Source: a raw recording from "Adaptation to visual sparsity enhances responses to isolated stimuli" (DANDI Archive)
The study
The authors image genetically targeted neurons of the motion-vision pathways in the optic lobe of living, head-fixed Drosophila while the fly views light and dark patterns. They ask whether and how these neurons adapt to stimulus sparsity, that is, whether contrast changes are rare and isolated or dense.

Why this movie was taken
It is one of many recordings across several cell types, made to compare responses to different visual statistics; it was not chosen for what it shows. Mi1 neurons (ON-pathway medulla cells) of a 2-7-day-old female express GCaMP6f (genotype listed as +;UASGC6f;R19F01), brighter when calcium rises. One two-photon plane, 930 nm excitation. Top: fluorescence. Bottom: difference from each pixel's median in this clip (grey none, white brighter, black dimmer). First 59.69 s of about 15 min; 195 frames, each averaging 4 raw frames, about 0.31 s apart at the stated 13 frames/s (the file also carries a conflicting rate of 3). Background was subtracted and the image smoothed; no bleaching or further motion correction was made for this clip. Speckle is photon noise; paired black and white edges may be tissue motion; faint stripes may be stray stimulus light. Stimulus identity and times are not recorded, nor is the scale; the picture may be rotated or mirrored.

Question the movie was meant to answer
Does calcium in Mi1 neurons change while the fly is in the visual stimulation experiment, and if so where, when and in which direction?

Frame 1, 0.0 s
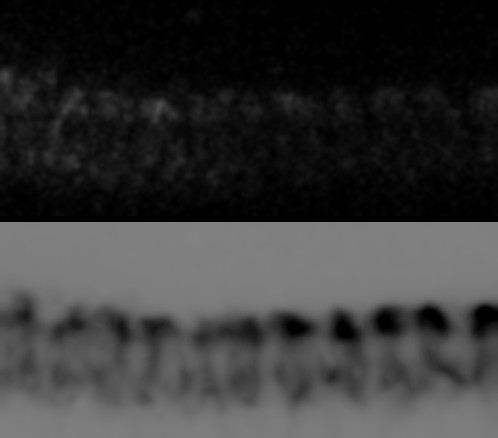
Mi1 neurons repeat once per medulla column, each serving one point in visual space, so this row of tufts with processes running between two bands is probably a line of neighbouring columns. From other work, each Mi1 arborises in layers M1, M5 and M9-10; which of these the two bands are cannot be settled from one plane. Light makes photoreceptors release histamine, which hyperpolarises the lamina neuron L1. L1 then releases less inhibitory glutamate, so Mi1 depolarises, calcium enters its arbors, and its acetylcholine helps drive the direction-selective T4 cells. Brightening should therefore raise GCaMP6f fluorescence and darkening lower it. The experiment asks whether this response is rescaled when contrast changes are rare rather than dense.

At the start, calcium appears low across the whole row: the arbors are barely visible, and nearly all lie below their own median for the clip. The deficit is greatest in the compact tufts of one band, toward one end of the row, and weaker in the processes and the other band. Because the difference is absolute, this could mark the most active arbors or simply those with more indicator. A shared low suggests a dark or unstimulated field before ON drive, though a scan start-up effect could also dim this first frame.

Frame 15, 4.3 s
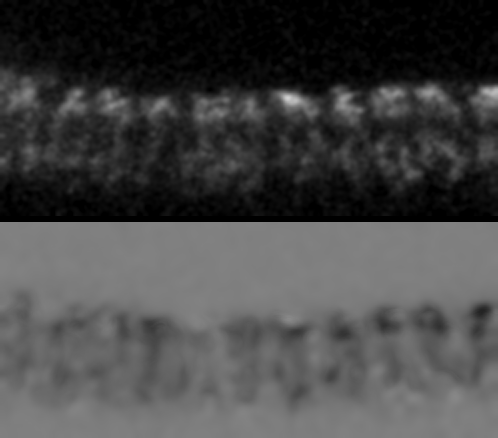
Mi1 calcium rises abruptly across the whole row between 4.0 and 4.3 s, following a weaker, partial episode. From 0.3 s the columns at the end away from the deepest deficit brightened to about half their median, with a fairly sharp limit near the middle of the row. They then faded, so by 3.7 s the row was again almost as dim as at the start. That return makes a scan start-up effect a poor explanation for the initial low.

The later rise is strongest in the tufts that had been most suppressed, and their other band brightens with them, with no delay that these frames can resolve. Arbors in two layers rising together would fit graded depolarisation spreading through each Mi1. Photon noise outside the neuropil, which grows with stray stimulus light, steps up in the same moment, so widespread light onset is the likeliest shared cause. The earlier episode has no such step and may reflect dim or local light. A focal shift could contribute, since a curved process seen earlier is no longer distinct. Even so, most columns reach only about 40-80% of their median, so this is partial recovery toward their usual level.

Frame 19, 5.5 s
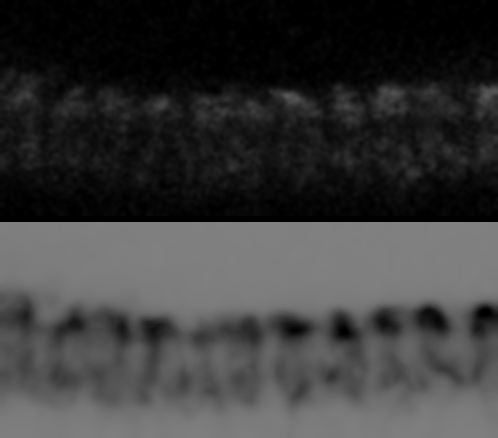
Mi1 calcium peaks near 4.6 s, then falls along the whole row, so the drive behind the rise lasts only about a second. At the peak, a few arbors in both bands just exceed their median. The decline is much the same everywhere: by 4.9 s each column has lost roughly 10-20% of its peak, and tufts and the other band keep falling together until nearly every tuft is far below its median at 5.5 s.

Stray stimulus light, judged from photon noise outside the neuropil, drops back between 4.9 and 5.2 s, so widespread darkening is the likeliest cause. L1 would depolarise and its glutamate inhibit Mi1, closing off calcium entry while existing calcium is cleared. From other work, this inhibition is shared between glutamate-gated chloride channels and GABA receptors (PMC6845231), so L1 need not act alone. The even timing argues against a dark edge sweeping across the columns. The tufts fade in place, which makes a sideways shift a poor explanation.

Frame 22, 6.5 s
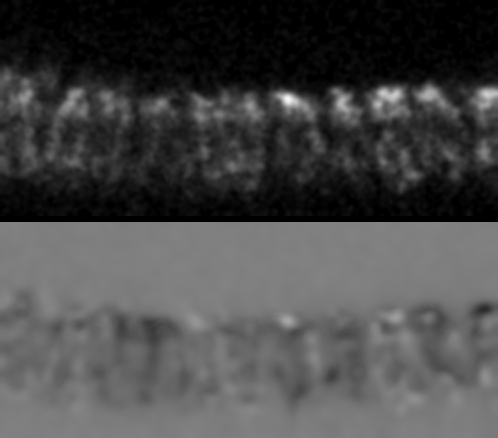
Mi1 calcium bottoms out at 5.8 s and then rebounds across the row, reaching about 40% of its median by 6.2 s and 70% by 6.5 s, so the neurons are driven again about two seconds after the previous rise. Photon noise outside the neuropil rises again by 6.2 s, so renewed stimulus light is the likeliest cause: L1 would hyperpolarise, inhibition would lift, and Mi1 would depolarise. The smaller first step may simply mean that the light began partway through that averaged frame, with GCaMP6f lagging calcium.

Recovery is widespread but unequal. Parts of a few tufts, and of the other band beneath one of them, now exceed their median, but no column does so as a whole. The weakest, in the half with the weaker initial deficit, reach only about half. The pattern resembles the previous rise, so these differences probably belong to the cells or to where they look.

The same tufts and connecting processes return in place, which favours reversible calcium change over lasting focal drift. Slight motion probably adds the paired edges on the endmost tuft. Two similar responses are too few to read as adaptation.

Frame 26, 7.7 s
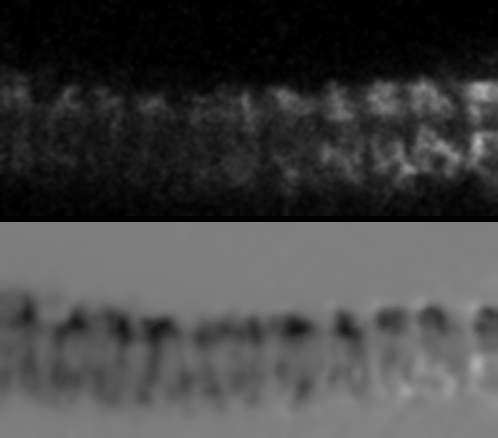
Mi1 columns now part ways: most lose calcium, while those at the end with the deepest initial deficit are driven again. From 6.5 to 7.1 s the tufts fade slowly, as expected of Mi1, whose ON response sags within about two seconds under maintained light (PMC6845231), then drop steeply together by 7.4 s. Stray stimulus light falls back at the same time, so darkening probably restores L1's inhibition.

The new rise begins by 7.4 s in the other band of the last two or three columns and is clear by 7.7 s, while the rest sink further below their median. It starts although stray light is still low, so it is not an answer to another widespread light pulse. A small bright patch or edge too dim to raise stray light remains possible. So does drive from inside the brain or from a movement of the fly.

In these columns the other band locally exceeds its median while the tufts recover only partly. In the two earlier rises both bands climbed together, so something differs here. Slight tissue displacement, suggested by pale rims beside the tufts, could exaggerate the difference.

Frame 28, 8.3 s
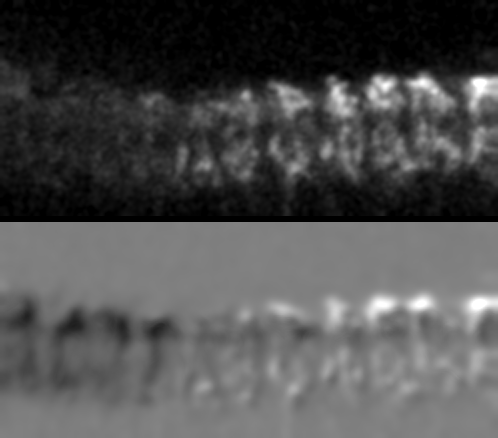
Mi1 columns switch on in sequence: the calcium rise that began in the last few columns advances column by column along the row. By 8.0 s about six columns are active, and by 8.3 s it has passed the middle of the row, while columns toward the other end stay far below their median. The front crosses about four columns in 0.6 s. A bright edge moving across visual space could do this, lifting L1's inhibition from each column in turn; from other work, T4 cells compare such staggered inputs to compute direction.

However, stray stimulus light rises widely at 8.0-8.3 s, and the columns ahead of the front do not answer it as they did the two earlier pulses. Depolarisation spreading within the neuropil, or with a movement of the fly, is therefore a serious alternative.

In the columns driven first, the tufts now outshine the other band, so their partial recovery at 7.7 s was a lag rather than a failure. Near the advancing front the other band still brightens first, by about 0.2 s. Bright outer and dim inner tuft margins show that the tissue has shifted outward, most at the end driven first. That may distort this comparison but poorly explains the spread.

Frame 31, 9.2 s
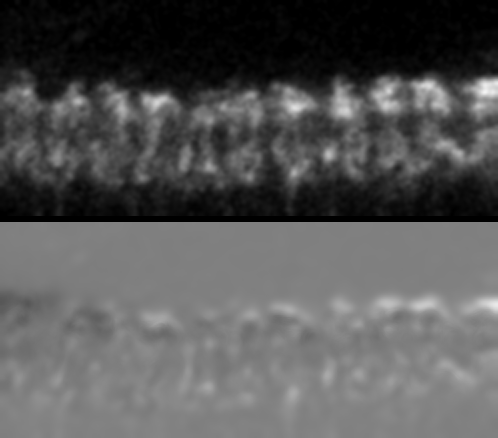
The Mi1 wave completes its run along the row. The column just ahead of the front lights up by 8.6 s, and the last three follow by 8.9 s and are still climbing at 9.2 s, though parts of their tufts remain below their median. The front keeps one direction and a steady speed, crossing the whole row in about 1.4 s, near eight columns per second.

Columns driven first stay bright throughout. Their tufts fade slightly by 9.2 s, but the other band does not, so displacement, shown by the pale tuft margins, explains the fade better than a relaxing ON response. Stray stimulus light drops back between 8.9 and 9.2 s, yet no column falls with it, unlike after the two earlier pulses. Light remaining behind a moving edge would therefore have to be too dim to register, and a sustained internal depolarisation could explain it as well.

In every column, including the one lit at 8.6 s, the other band reaches half its rise before the tuft, by about 0.2 s on average, with the connecting process mostly between. Calcium may enter the other band first or load faster there, although the tissue shift makes this order uncertain.

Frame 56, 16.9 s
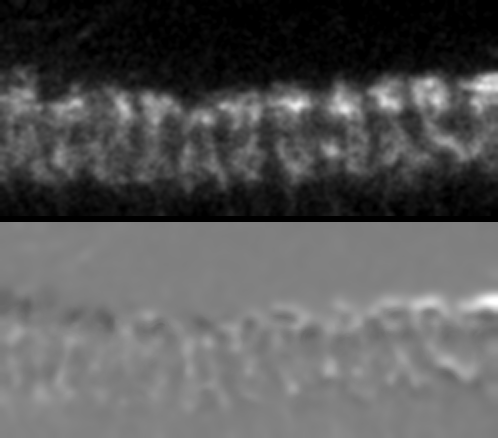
Mi1 calcium settles onto a plateau that no longer follows light. After the wave the whole row stays within about a tenth of its median for almost eight seconds, with no front, shared drop or rebound. Meanwhile, stray light outside the neuropil shows four more widespread pulses, each about a second long, at roughly two-second intervals. The first two such pulses raised the arbors by nearly half their median and the dark gaps returned them; these move them by no more than a few percent. In another Mi1 recording of this study, calcium follows all seven pulses of the same series.

Steady light or grey therefore cannot explain this plateau. The calcium level also lies well above the peaks of the earlier light responses. Mi1 may be held depolarised by something other than the screen, GCaMP6f may be near its ceiling, or visual drive to these columns may have failed.

Bright outer and dim inner tuft margins persist while the tufts hold their brightness, and the curved process becomes distinct again. The tissue shift that came with the wave is therefore lasting, but the same columns remain in view, so loss of the cells from focus cannot explain the silence.

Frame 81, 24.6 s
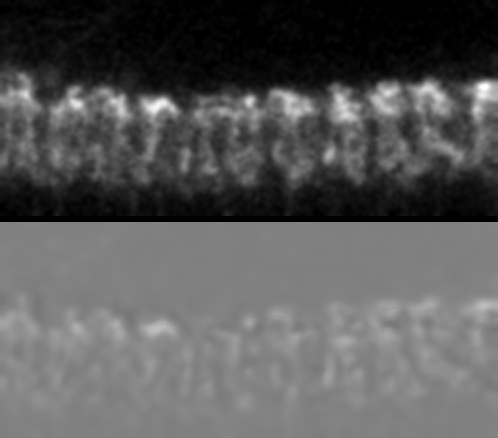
Mi1 neurons stay on their plateau for almost eight more seconds: no front, shared fall or rebound appears along the row. The stray-light pulses end at about 17.3 s, so unchanging light may contribute to the quiet from here on. The plateau began while light was still pulsing, however, so light is unlikely to have set its level. Calcium entry must be balanced by pumping and buffering at a level above the earlier light responses.

Both layers climb together by about 10% between 17 and 21 s and then level off. Over the same seconds, bright outer rims on the tufts at one end and dim margins at the other soften, as the tissue eases back toward its usual position. The climb is therefore probably better alignment at least in part, though a small further calcium rise would look the same.

With those margins faded, most tufts sit slightly above their median. One, in the half of the row with the weaker initial deficit, brightens from about 20.9 s, but it also becomes a sharper arch, so better focus may explain it as well as calcium.

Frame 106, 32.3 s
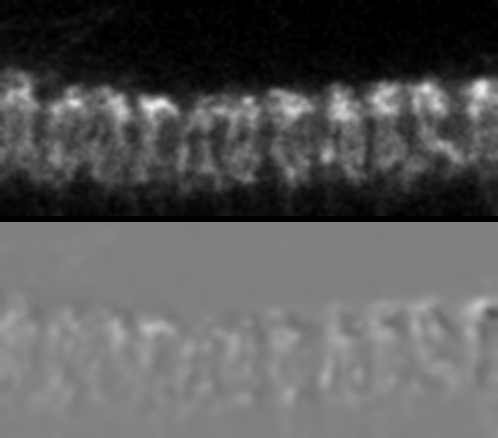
Mi1 calcium holds its plateau for a third stretch of nearly eight seconds, so the row has now gone about 23 s without a front, shared drop or rebound. Tufts and the other band stay within a few percent of the same level, which suggests that calcium entry is still balanced by pumping and buffering. No obvious run-down appears either. What sustains the entry is unknown: the row stopped following light pulses when this plateau began, so unchanging light alone is a poor explanation, and the lack of change says nothing about adaptation.

The visible changes are mostly mechanical. The tissue sways slightly from side to side about every 0.6 s, so the processes look blurred in one frame and separate into crisp strands in the next. The endmost tuft, at the end with the deepest initial deficit, narrows and gains a bright side beside a dim patch by 32.3 s, as a small displacement would produce. The arch-shaped tuft's excess persists to about 28 s and then weakens as this shift develops, which favours focus over a calcium rise there.

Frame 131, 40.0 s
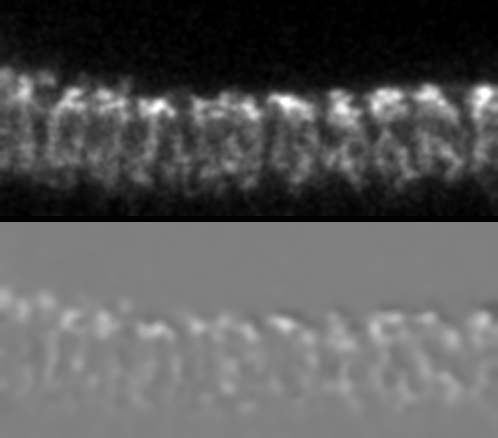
The Mi1 plateau wavers for the first time, though no front or deep shared drop crosses the row. From about 34.5 s both layers sink gently along the whole row, the tufts by about a tenth and the other band by about 15%, reach a minimum near 36 s, and climb back by 38 s. The arbors keep their positions and outlines through this dip, so a small shared calcium fall is as likely as a change in focus. Its cause is unclear, since nothing here reports the stimulus.

A second, briefer dip is local. At 38.5-39.1 s the columns toward the end with the weaker initial deficit lose roughly a tenth of their signal in tufts and other band, the endmost of them last, and recover within 0.6 s. Something small and dark passing those visual points would fit, and would mean that visual drive is returning, but the change is slight.

From 37.5 s the tissue also tilts. Small extra branches appear beyond the tufts at that same end, and the curved process near the other end changes shape, as expected if the plane now cuts different parts of the same cells. The modest excess in most tufts at 40.0 s is therefore probably partly optical.

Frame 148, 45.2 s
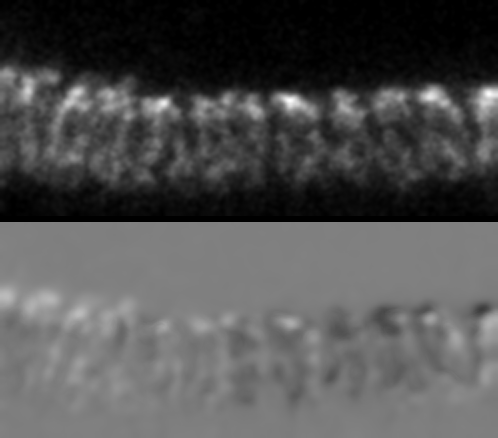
The plateau, which has lasted since about 9 s, now gives way in part of the row: Mi1 signal sinks in the columns from the middle toward the end with the deepest initial deficit. The row changes little until 42.5 s. From 43.4 s these columns slip, and by 45.2 s two neighbouring tufts, their processes and the other band beneath them are mostly below their median, while the far columns stay above theirs.

Tufts and the other band fading together, with their outlines largely kept, would fit a modest calcium fall, probably from local darkening that restores L1's glutamatergic inhibition. The decline takes roughly two seconds, far slower than the earlier shared drops, so gradual or partial dimming fits better than an abrupt dark edge.

Tissue movement also contributes: the tufts nearest that end show dark outer rims beside brighter inner parts. A slight tilt of the plane could therefore dim this half alone, so a calcium response remains provisional.

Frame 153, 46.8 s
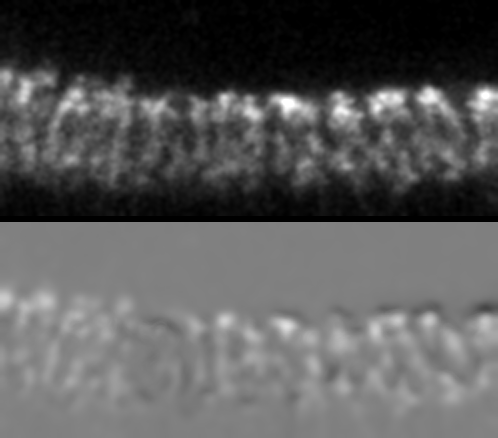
Mi1 calcium recovers in the columns that had just sunk, so the local dimming reversed within a few seconds. Columns near the middle of the row regain signal first, by 45.8-46.2 s. Those nearer the end with the deepest initial deficit follow by 46.5 s, and the column between them lags until 46.8 s, when its tuft and other band brighten together. On this side recovery closes in from both directions, as if a local dark area shrank and inhibition lifted column by column.

In the other half, a weaker response travels. A brief rise, clearest in the other band, begins at the middle at 46.2 s and moves toward the end with the weaker initial deficit, and by 46.8 s a dip in tuft and processes follows it, starting in a column between the middle and that end. A rise and then a fall passing column after column would fit a light-dark border moving across visual space, with L1's inhibition lifting and returning in turn.

Dark outer rims persist on the tufts while their bodies and processes brighten in place. This weakens my suggestion that tilt alone caused the dimming, although sharper focus may add to the rise.

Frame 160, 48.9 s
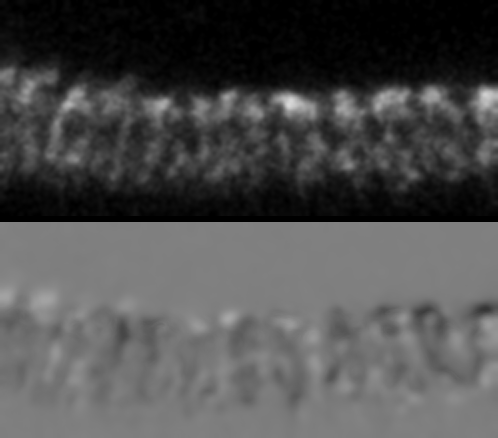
A Mi1 calcium dip first runs along half of the row, then most of the row falls. The dip that began in one column at 46.8 s moves toward the end with the weaker initial deficit: neighbouring columns reach their low at 47.1 and 47.4 s and the endmost at 47.7 s, in both layers, each partly recovering as the next one dims. A shallow wave of about four columns per second fits a dark bar or edge passing successive visual points, and not a single local drop.

Columns toward the deepest-deficit end hold above or near their median until about 48.0 s. Then the whole row fades together, and by 48.9 s tufts, processes and the other band are dimmer almost everywhere. Both layers weakening in step, with outlines kept, fits Mi1 losing depolarising drive, probably because darkening restores L1's inhibition and calcium pumps then clear the arbors. The fall is steady from 48.0 s and so far shallower than the early shared drops, so it may be partial dimming or the start of a larger one.

Some tuft tips stay bright and dark outer rims persist, reflecting the existing displacement. A focal change could still contribute to the dimming.

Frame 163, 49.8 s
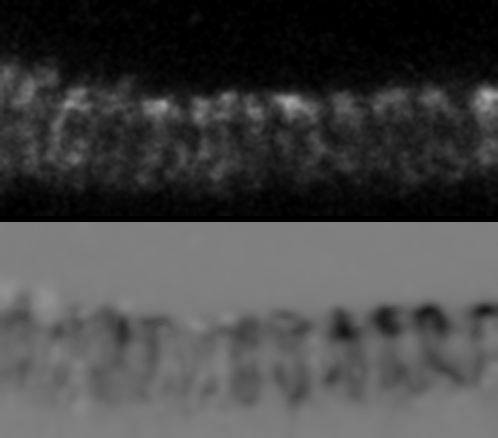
Mi1 calcium keeps falling, so the drop seen at 48.9 s was the start of a larger decline rather than a brief partial dip. The deepest loss is in three neighbouring columns just inside the end with the deepest initial deficit. Their tufts, processes and other band fade steadily through 49.2 and 49.5 s, and by 49.8 s stand at little more than a third of their median. Dark rims have spread into the tuft bodies while the outlines stay in place, which favours a real calcium fall over displacement alone.

Darkening at those visual points is the likely cause: L1's glutamate would inhibit Mi1, reducing calcium entry while pumps clear the arbors. The endmost column and several middle tufts lose less, keeping about half to three-quarters of their median, so darkening may be uneven or arrive at different times. The fall has already lasted about two seconds, longer than the shared drop that began at 4.6 s and was over in little more than one. That makes an abrupt, uniform light-off less likely, and a focal change could still add to it.

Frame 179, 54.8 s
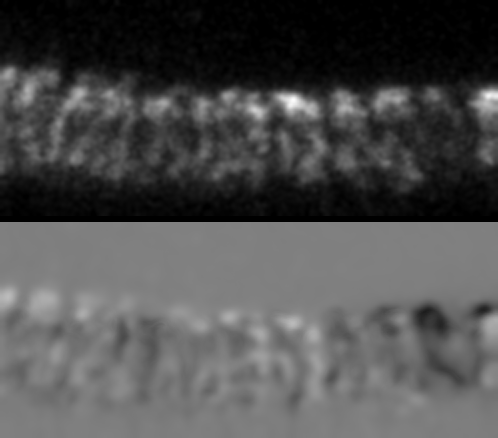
Mi1 calcium stays low from about 51 to 53 s, then returns as a second wave, this time running the opposite way along the row. The decline first spreads: the endmost column, spared at 49.8 s, also dims, while a few columns at the far end, where the initial deficit was weaker, keep about half their median and brighten slightly around 51.4 s. From 53.2 s those far columns rise again. By 53.8 s the rise includes the middle tufts, with their processes and other band, and by 54.8 s the next two columns have switched on.

This ordered recruitment suggests a bright edge crossing visual space in reverse, lifting L1's inhibition column by column. Successively brightening patches could look similar. Strong recovery of both layers in place makes focal drift a weaker explanation for the preceding fall.

The endmost column is also bright by 54.8 s, yet the one just inside it stays low, so the order is imperfect. That visual point may still be dark, but a persistent dark outer rim on the endmost tuft shows displacement remains there.

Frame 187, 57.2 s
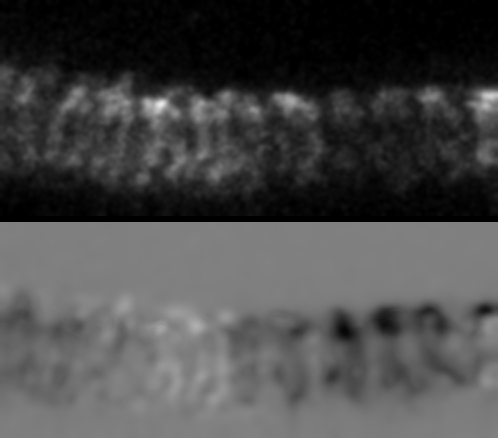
A narrow band of Mi1 calcium now runs along the row while the columns behind and beyond it fall. The second rise reaches the column just inside the deepest-deficit end by 55.7 s, though only to about 60% of its median. One or two columns between the middle and the far end had risen only partly, to about 70%, and sagged to about half by 56.3 s. The band then starts at the far end at 56.3 s, reaches the next column by 56.6 s and these lagging columns by 56.9 s, and is one column further on by 57.2 s, with tufts, processes and other band rising together.

Such a moving peak, near four columns per second, fits a thin bright bar or a bright stripe between dark ones, lifting inhibition from each Mi1 in turn. The lagging columns were therefore still able to respond; the earlier wave drove them weakly.

Meanwhile three or four columns toward the deepest-deficit end lose calcium from 56.6 s, the middle tufts follow by 57.2 s, and the far columns fade as the band leaves them. Simultaneous gain and loss in place is hard to get from a shared focal change. It fits light reaching some visual points while darkness restores inhibition at others. The endmost column stays bright beneath its dark rim, so displacement persists there.

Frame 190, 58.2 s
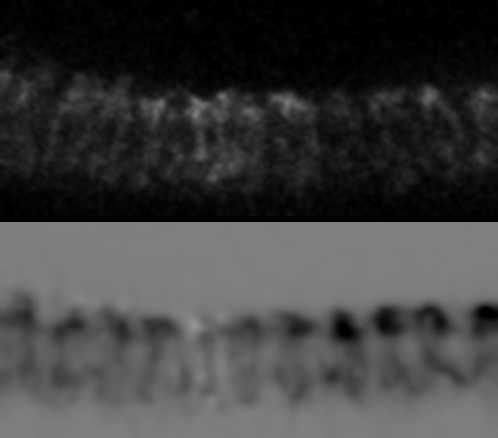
Mi1 calcium falls across nearly the whole row, and the last columns to lose it are those reached by the moving band. At 57.5 s two or three columns between the middle and the far end still brighten in tuft, process and other band, one column further toward the deepest-deficit end than at 57.2 s, while their far-end neighbours fade. This continues the steady advance of the band since 56.3 s, so a small bright bar moving across visual space is the likeliest cause. By 57.8 s these columns are fading too, and by 58.2 s only parts of them stay near or above their median. The band is lost near the middle of the row, as if the bar ended or the field went dark there.

Darkness would let L1's glutamate inhibit each Mi1 again while pumps clear its calcium. The endmost column, isolated from that group, loses its signal in tuft and other band between 57.5 and 58.2 s. Its dark rim was earlier mostly displacement, but the loss of both layers now suggests a calcium fall. A focal change could add to the dimming, but explains its staggered timing poorly.

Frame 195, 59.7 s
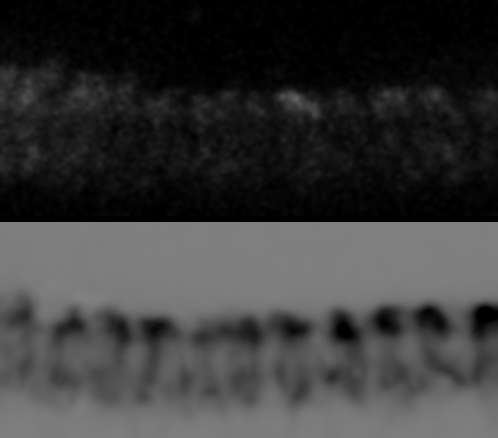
Mi1 calcium finishes falling, reaching a low across nearly the whole row by about 59.4 s. The small group that was last active loses signal in tufts, processes and other band together, mostly by 59.1 s. The outlines stay in place, so this fits darkness restoring L1's glutamatergic inhibition while pumps clear residual calcium. A change in focus could still contribute.

By 59.7 s the columns at the far end have regained a little signal, and one tuft just beyond the middle brightens too. A new response may be starting, but the change is small and the clip ends here.

Over the minute, Mi1 calcium does change in both directions. Only the first two shared rises and falls can be tied to light, because they follow pulses of stray stimulus light. The wave that followed began in darkness and left a high plateau that ignored further pulses, so it may not have been visual. The later moving rises and dips look like edges or bars crossing visual space, but nothing in the clip reports their timing, and adaptation cannot be tested.

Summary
Mi1 neurons repeat once per medulla column and carry ON signals to T4 cells. From other work, light hyperpolarises L1 and lifts inhibition, both glutamatergic and GABAergic (PMC6845231), so Mi1 depolarises and calcium enters its arbors; darkness reverses this. In this movie, GCaMP6f signal started low, then twice rose across the whole row (from 4.0 and 5.8 s) and fell (by 5.8 and 7.4 s), in step with two pulses of stray stimulus light. From 7.4 to 9 s a wave recruited every column in order from the end with the deepest initial deficit, at about eight columns per second, starting while stray light was low. It left a high plateau that lasted until about 43 s and ignored the remaining light pulses up to 17 s; a gentle shared dip came near 36 s. Part of the row dimmed by 45.2 s and recovered by 46.8 s as a brief rise and dip ran toward the far end. A wider decline bottomed out at 51-53 s. A roughly reversed rise followed from 53.2 s, then a narrow band moved from the far end to the middle between 56.3 and 57.5 s, and nearly all columns were low again by 59.4 s.

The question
Yes for calcium, only partly for its visual cause. Calcium very probably changes in both directions, in tufts, processes and the other band of nearly every column. The shared rises at 4.3 and 6.5 s and falls at 5.5 and 7.4 s follow light on and light off, judged from photon noise outside the neuropil. At 8.3 s driven columns are bright while others remain low, and at 57.2 s some gain as others lose; a uniform focal change explains these poorly. The tissue shifted outward during the wave and tilted later, so motion contributes, and modest dimming such as that at 36 or 45.2 s is less certain. The stimulus after 17 s is not readable from the clip, so the later responses cannot be tied to light, nor can adaptation to sparsity be tested.

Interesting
1. After the wave, Mi1 stays above its earlier light-response peaks and stops following light pulses that drive it in another fly of the study. It may be held depolarised by something other than the screen, such as a movement-linked state or a spreading depolarisation, or the indicator may be near its ceiling. Fairly sure of the pattern, unsure of the cause. Test: voltage imaging with behaviour video and a recorded stimulus clock.

2. In the first wave the other band leads the tufts in every column, by about 0.2 s, but not in the two shared rises. The wave may enter Mi1 by a different route from light, or calcium may load differently between layers. Low to moderate confidence, because the tissue shifted then. Test: faster imaging with a calcium-insensitive reference, in identified layers.

3. At 46-47.7 s a rise and dip move toward the far end, and at 56.3-57.5 s a bright band moves back, both near four columns per second, about half the speed of the first wave. Moving edges or bars are likeliest. Fairly sure of the order, unsure of the cause. Test: map each column's receptive field and repeat identical edges in both directions.

